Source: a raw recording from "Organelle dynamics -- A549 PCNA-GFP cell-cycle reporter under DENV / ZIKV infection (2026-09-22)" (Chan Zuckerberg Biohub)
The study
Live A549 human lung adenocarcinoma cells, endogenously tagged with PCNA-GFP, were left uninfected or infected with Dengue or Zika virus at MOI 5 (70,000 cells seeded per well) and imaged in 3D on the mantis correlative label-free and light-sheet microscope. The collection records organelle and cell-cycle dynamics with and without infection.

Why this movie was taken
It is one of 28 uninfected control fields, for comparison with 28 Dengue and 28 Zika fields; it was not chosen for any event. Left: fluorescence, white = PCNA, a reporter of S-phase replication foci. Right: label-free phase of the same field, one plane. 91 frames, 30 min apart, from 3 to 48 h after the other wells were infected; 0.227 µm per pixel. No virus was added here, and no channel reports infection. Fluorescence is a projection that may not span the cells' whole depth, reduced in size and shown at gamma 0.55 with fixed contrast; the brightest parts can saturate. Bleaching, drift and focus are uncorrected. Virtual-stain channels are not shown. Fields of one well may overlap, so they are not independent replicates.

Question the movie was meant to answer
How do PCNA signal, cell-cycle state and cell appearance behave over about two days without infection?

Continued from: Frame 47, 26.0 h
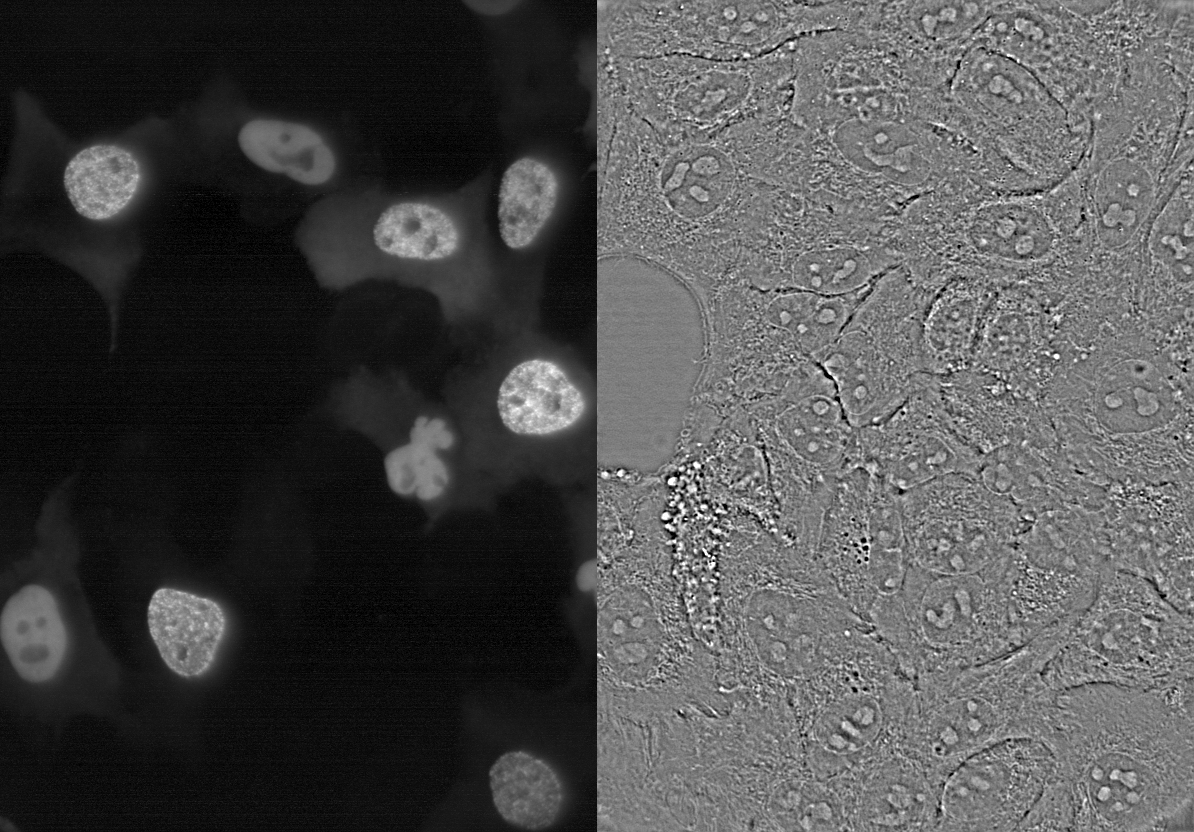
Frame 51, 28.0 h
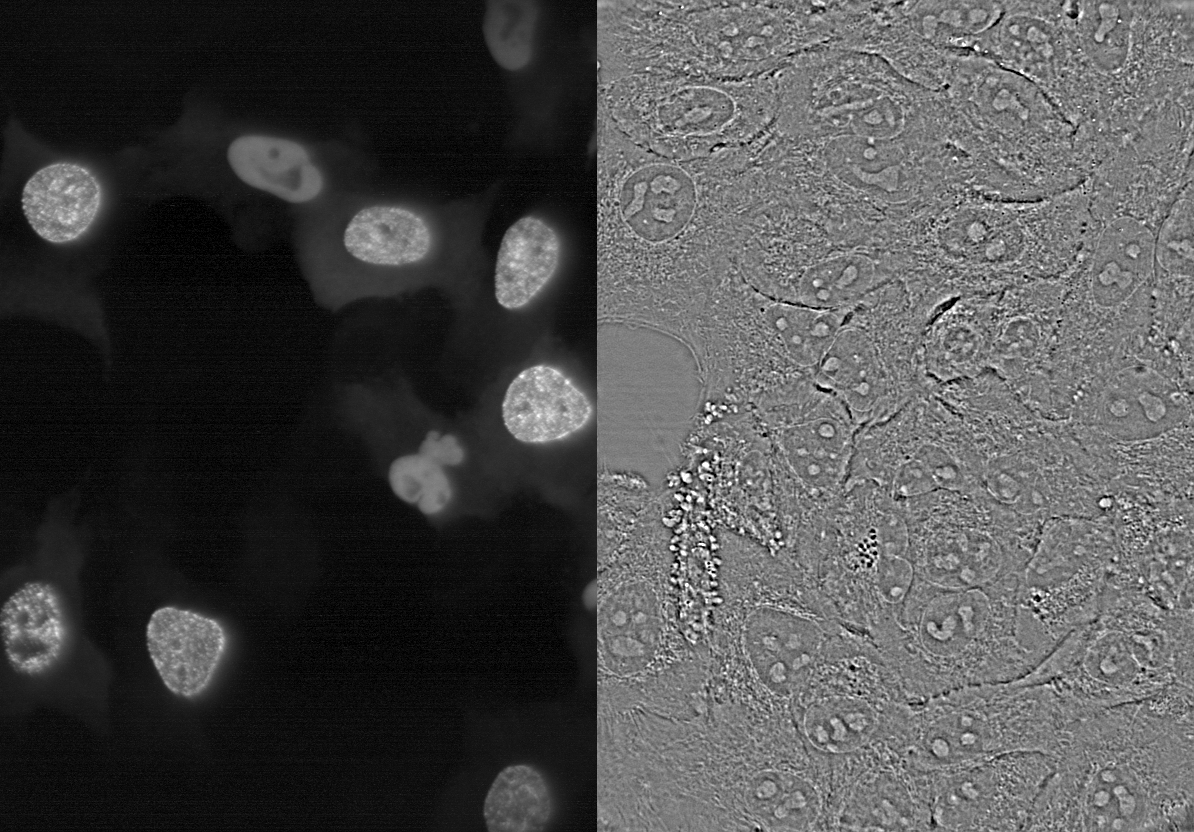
The second cell of the lower PCNA-positive pair enters S phase at last. Its nucleus is smooth, apart from its nucleoli, through 27.0 h, at most faintly grainy at 27.5 h and packed with bright foci at 28.0 h, so PCNA probably loaded at many origins within about one frame. Its long smooth state was therefore probably G1, lasting at least 24.5 h. If the two are sisters, they entered S phase about 11.5 h apart, which suggests that the decision to replicate is made cell by cell. Its neighbour is still replicating after those 11.5 h, with fine internal foci and brighter spots along the nuclear rim.

In the upper replicating cells, the foci spread more evenly and the dark nucleolar areas shrink, as if S phase is progressing. The brightest nucleus also gains spots at its rim, perhaps a move toward late-replicating chromatin. The upper smooth and lobed nuclei stay without foci.

The free-edge replicating cell keeps migrating outward, and its thin trailing tail broadens and fades. Bordering cells continue to fill the gap from its upper end.

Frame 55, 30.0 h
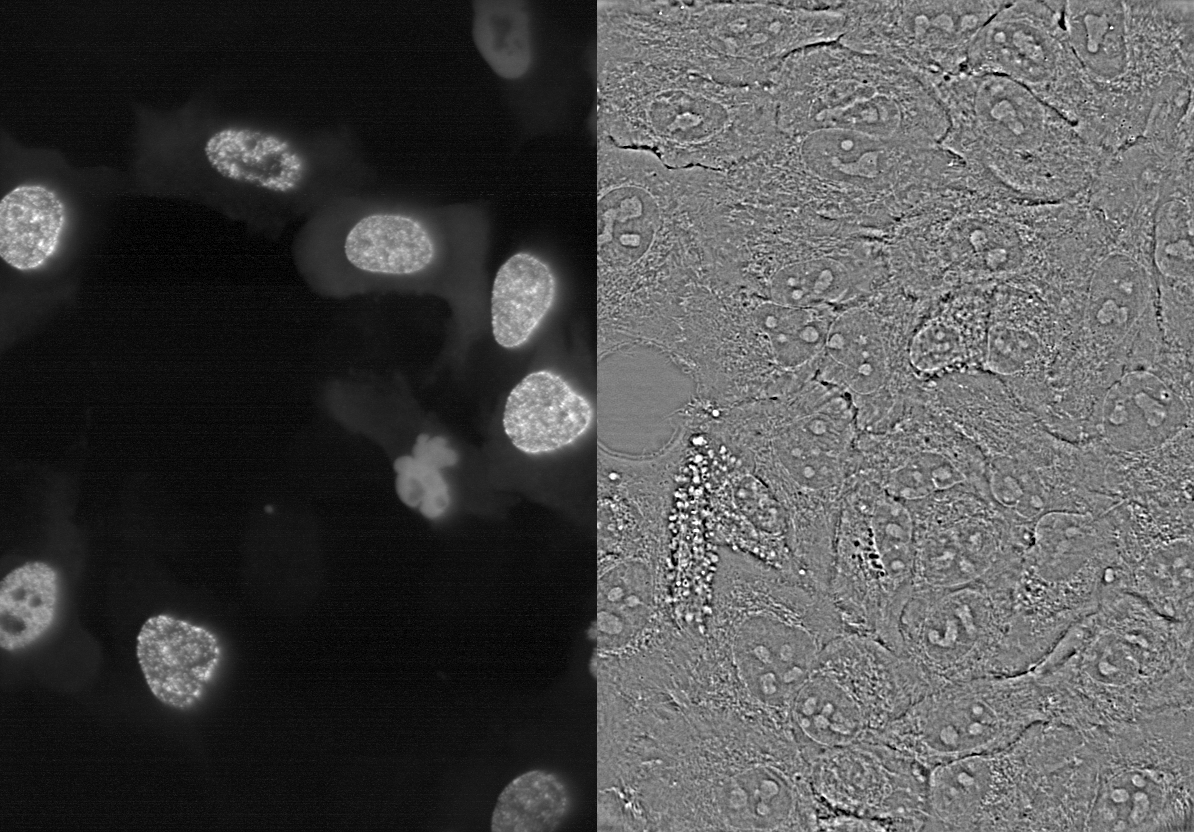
The upper smooth nucleus, between the free-edge cell and the cell with strong cytoplasmic PCNA, enters S phase. It is still smooth at 29.0 h and full of separate, intense foci by 29.5 h, again a switch within one frame. Traced back, it belongs to a daughter of the division at 4.5 h, so its long focus-free state was G1, about 25 h long. The other daughter, the brightest nucleus, entered S phase at 19.5 h, so these sisters start replication about 10 h apart. The lobed nucleus and a dimmer one at the upper edge still show no foci.

The lower pair remains out of step. The later entrant swaps its intense foci for a finer, denser pattern within two hours, as earlier entrants did, while its nucleoli stay free of PCNA. The earlier one, replicating for about 13.5 h, now has fewer, coarser foci at the rim and inside, fitting late S phase and clustered late-replicating chromatin.

At the lower edge of the field, a cell without evident PCNA is rounded at 29.5 h and no longer round at 30.0 h; a quick division is likely, but two daughters are not clearly resolved. The edge gap keeps shrinking and rounding as its neighbours advance.

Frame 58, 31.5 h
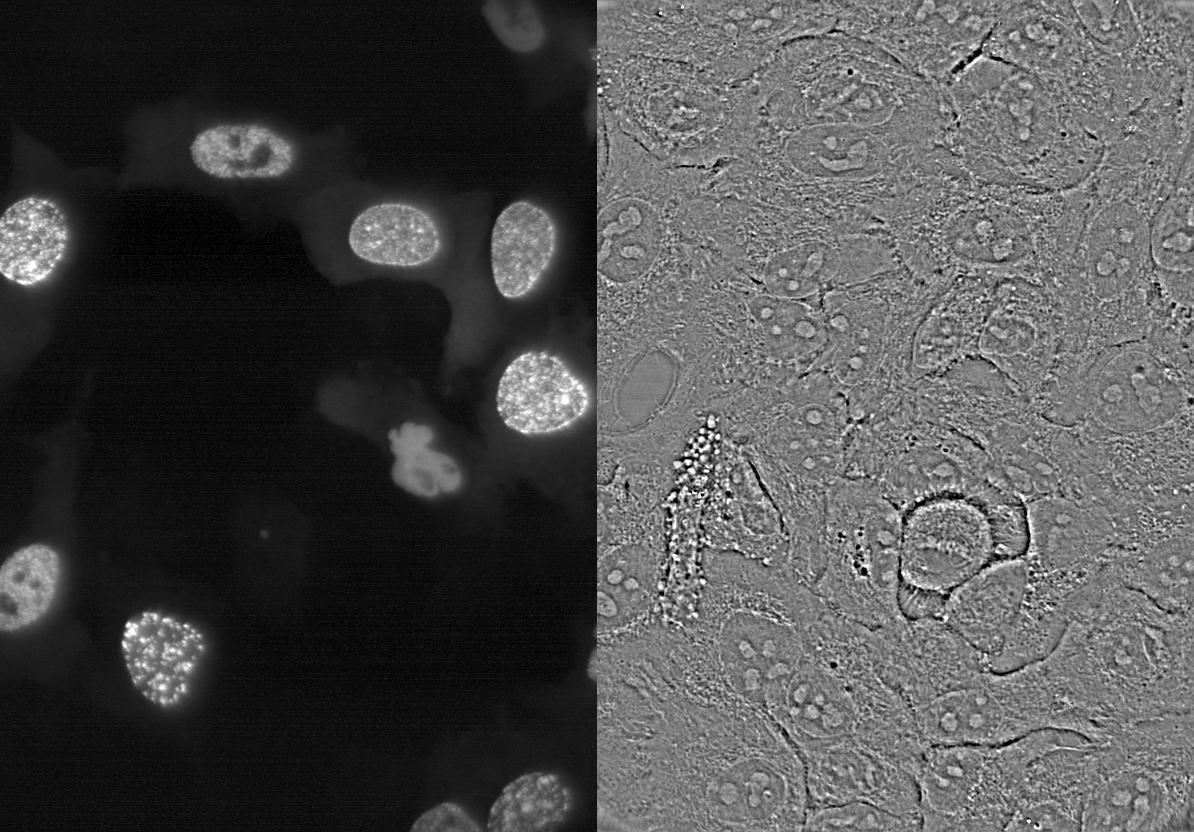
Two neighbouring cells without evident PCNA signal enter mitosis about half an hour apart. The lower cell's nucleoli have faded by 30.5 h and the upper cell's by 31.0 h, fitting prophase disassembly. The lower cell is round at 31.0 h with a band like a metaphase plate. By 31.5 h it is flatter, while the upper cell has rounded with a similar band and a tethered, pulled-in margin. The lower cell has probably left mitosis, but two daughters are not clear.

The replicating cells progress. The first S-phase cell of the lower pair, after about 15 h, concentrates PCNA into fewer, larger, brighter foci, strengthening the late-S reading. The free-edge cell and the brightest nucleus, each about 11.5-12 h in, also coarsen; the latter keeps rim spots. The newest entrant trades separate foci for a finer, denser pattern around dark nucleoli, repeating the early-S course. The lobed nucleus still shows no foci.

The edge gap keeps closing at a broadly steady rate, from about 360 square micrometres at 30.0 h to 100 at 31.5 h, and becomes a narrow oval ringed by advancing cells; spreading explains this without a sudden contraction.

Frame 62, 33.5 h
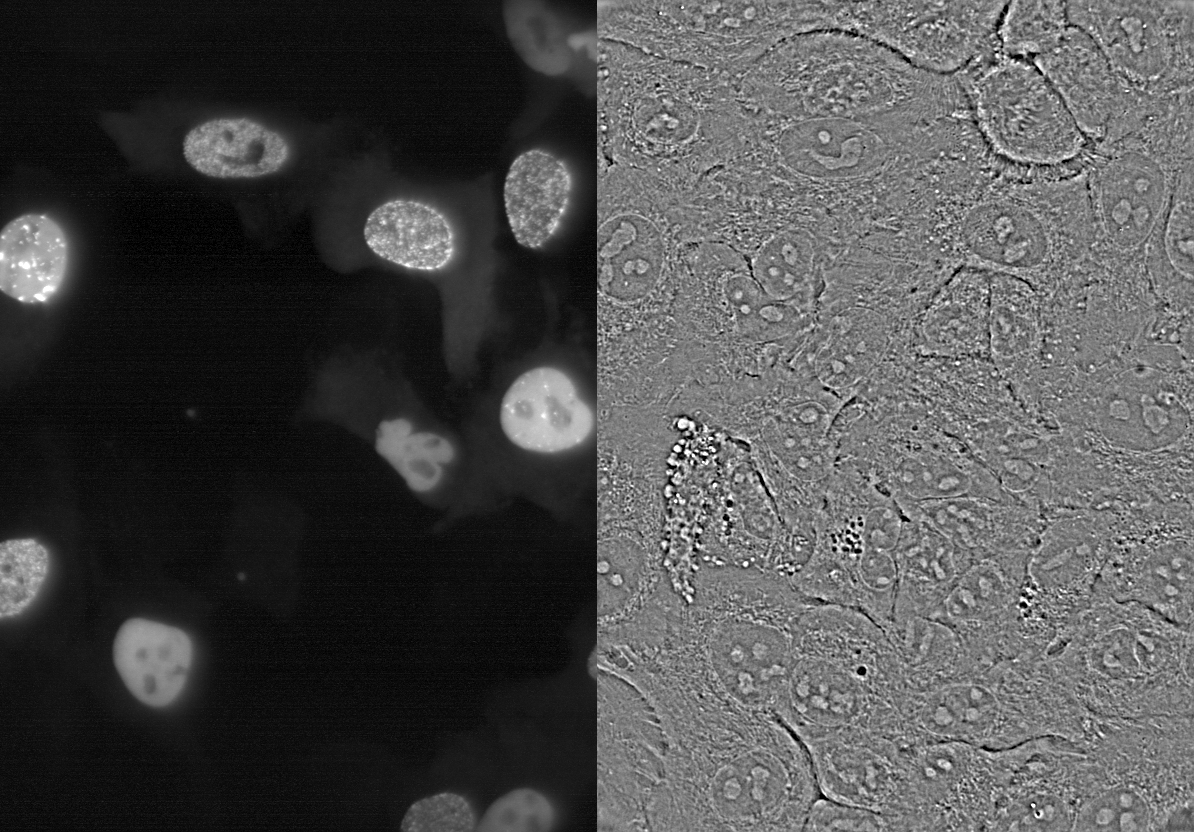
Four cells finish DNA replication or come close, so G2 now becomes the main new state. Late-replicating clusters keep PCNA in ever larger, brighter foci, then release it into the nucleoplasm within about one frame. The first S-phase cell of the lower pair keeps only a few foci at 32.0 h and none by 32.5 h, putting its S phase near 15.5-16 h. The nucleus at the lower edge, replicating since 16.0 h, turns smooth by 33.0 h, the longest S phase here at about 17 h. The brightest nucleus and the free-edge cell retain only residual foci at 33.5 h, about 14 h after entry. Their smoothness now follows observed S phase, so G2 is well supported.

The two replicating nuclei above gain rim foci, suggesting mid-to-late S, while the newest entrant stays finely speckled and the lobed nucleus focus-free.

The two neighbouring mitotic cells have flattened by 32.0 h, and four small nuclei re-form there, fitting two pairs of daughters. Near the upper edge, one cell rounds at 33.0 h and a larger neighbour at 33.5 h, with a plate-like band and retraction fibres. The edge gap closes by about 32.5 h, and the blebbed cell broadens.

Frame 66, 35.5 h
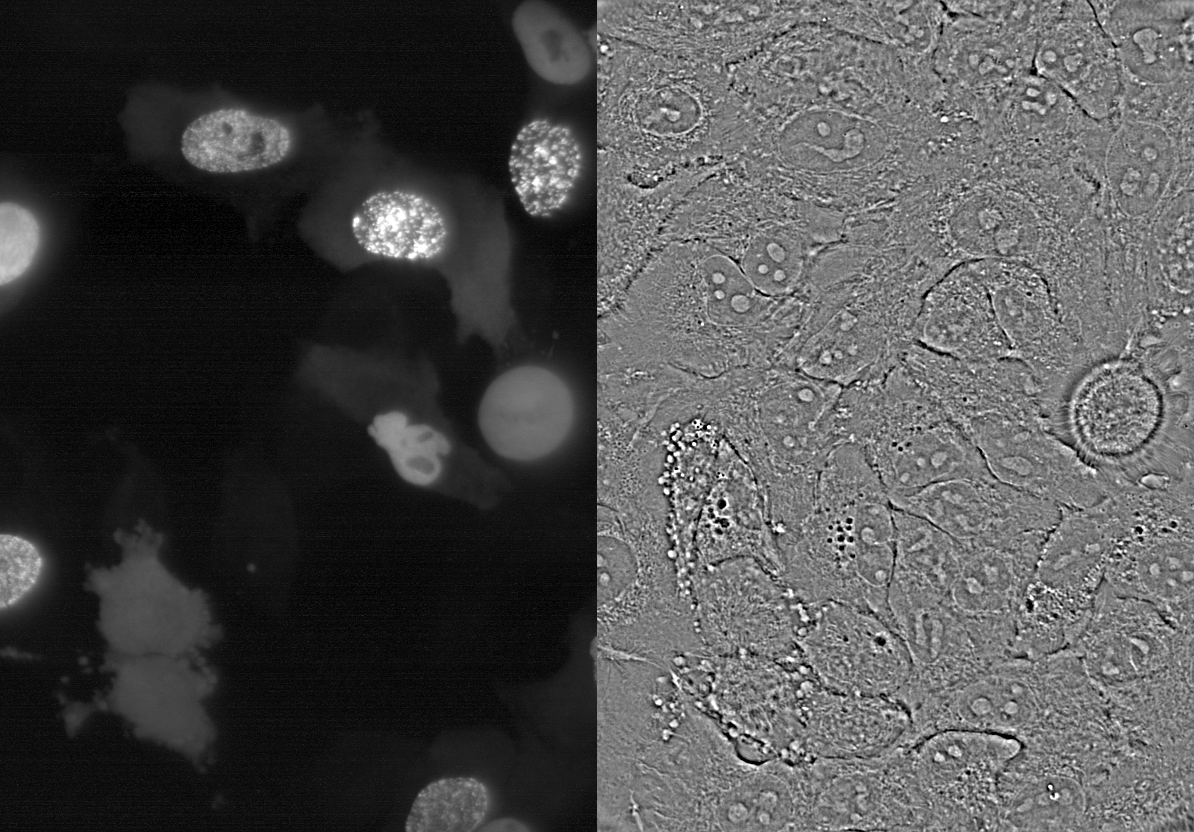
Two PCNA-positive cells followed through S phase now reach mitosis, confirming that their smooth nuclei were in G2. The first S-phase cell of the lower pair is still smooth at 34.5 h; by 35.0 h it has rounded on retraction fibres, with PCNA dispersed through it and a dark band where aligned chromosomes probably exclude it. By 35.5 h it is two blebbing daughters, so its G2 lasted about 2-2.5 h. The brightest nucleus loses its last foci by 34.0 h, and the cell is round by 35.5 h with dispersed PCNA and a faint band, suggesting metaphase after a G2 of about 1.5 h. The free-edge nucleus also turns smooth by 34.0 h and stays in G2.

The two nuclei with rim foci now gather PCNA into larger, brighter clusters, fitting late S. The newest entrant and the lower pair's later cell stay finely speckled, and the lobed nucleus focus-free.

Cells without evident PCNA also divide: the banded cell near the upper edge is two flattening cells by 34.0-34.5 h, a neighbour rounds at 34.5 h and becomes a pair by 35.0 h, and one beside the first S-phase cell rounds almost simultaneously with it.

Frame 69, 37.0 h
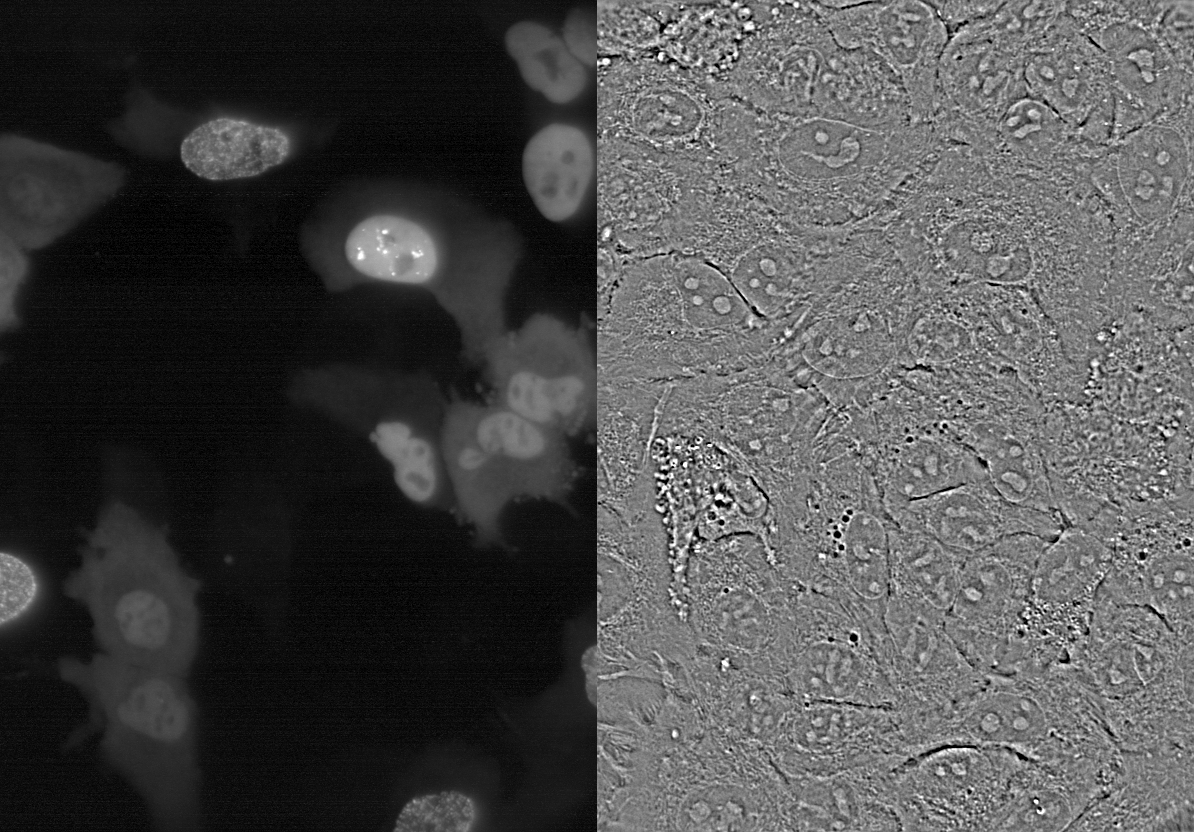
The tracked S-phase cohort now passes through division. The brightest-nucleus cell, with a metaphase-like band at 35.5 h, is two blebbing daughters by 36.0 h that are already re-importing PCNA, so exit from mitosis is quick. Their nuclei re-form with lobes, and one has a smaller PCNA-positive body beside it; this may be a lobe or a micronucleus from a lagging chromosome, and the old lobed nucleus might have arisen similarly. The free-edge cell, still in G2 at 35.5 h, has dispersed PCNA at 36.0 h and probably forms two daughters by 36.5 h, after a G2 of about 2 h. The first S-phase cell's daughters re-spread as early G1 cells, with PCNA still abundant in the cytoplasm.

Behind them, the nucleus farthest from the free edge drops to a few foci by 36.5 h and is smooth at 37.0 h, an S phase of about 15 h. Its neighbour with strong cytoplasmic PCNA follows half an hour later, with residual clusters. As clusters disassemble, nucleoplasmic PCNA rises. The newest entrant remains finely speckled, with PCNA along its rim.

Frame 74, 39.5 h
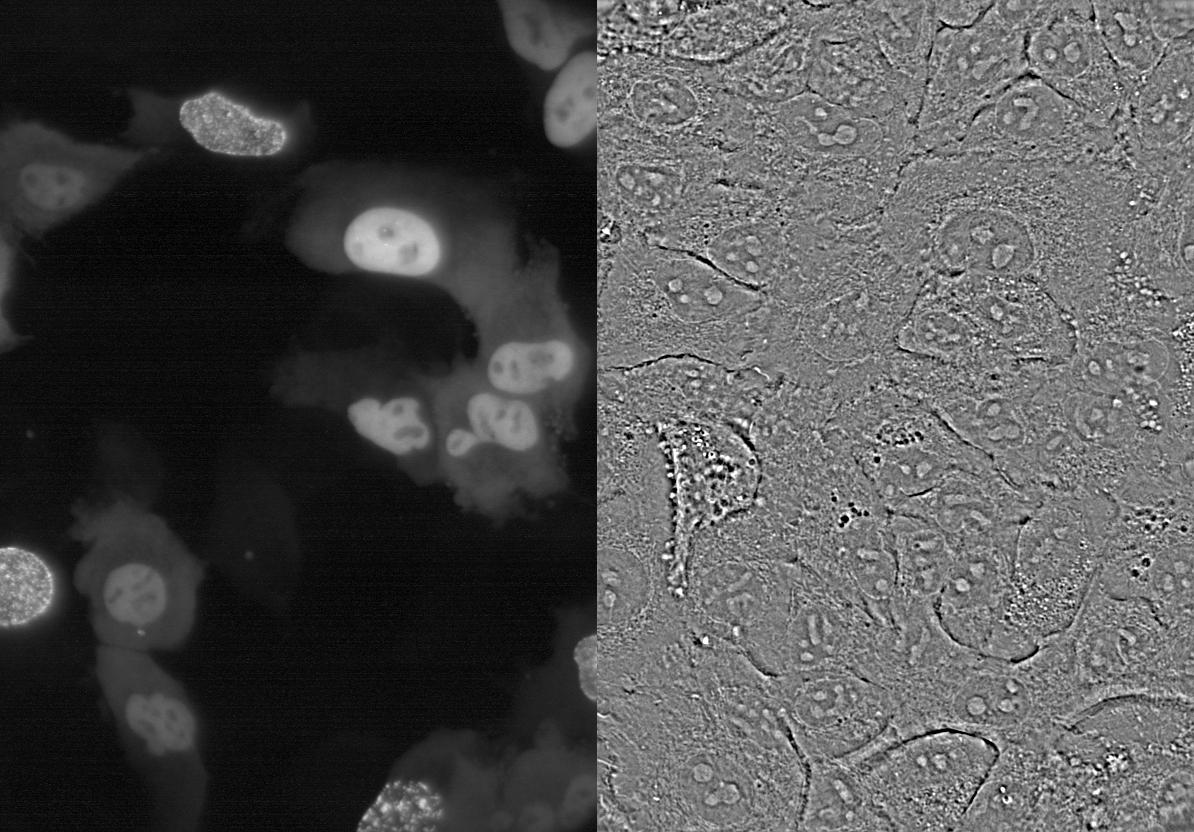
The cell with strong cytoplasmic PCNA finishes S phase: it releases its residual clusters between 37.0 and 37.5 h and then stays smooth, giving an S phase of about 13.5 h followed by G2. The nucleus farthest from the free edge is also still smooth and undivided at 39.5 h, so its G2 already lasts at least 2.5 h.

The newest entrant, about 10 h into S phase, now lines its increasingly indented rim with PCNA foci, probably as peripheral chromatin replicates. A nucleus at the lower edge gathers PCNA into coarse clusters, fitting late S.

The recent daughters settle into early G1 as their nuclei concentrate PCNA. The small body beside one daughter nucleus persists and from 38.5 h shows a thin neck toward it, which favours a necked lobe, though a touching micronucleus is not excluded. At the lower edge, a faintly fluorescent cell rounds, blebs at 39.0 h and re-spreads, probably dividing; it may be the cell that finished S phase there at 33.0 h. Beside the long-blebbed cell, a neighbour whose nucleoli fade pulls in at 38.0 h with a band like a metaphase plate and is spread again by 38.5-39.0 h, so it probably divides too.

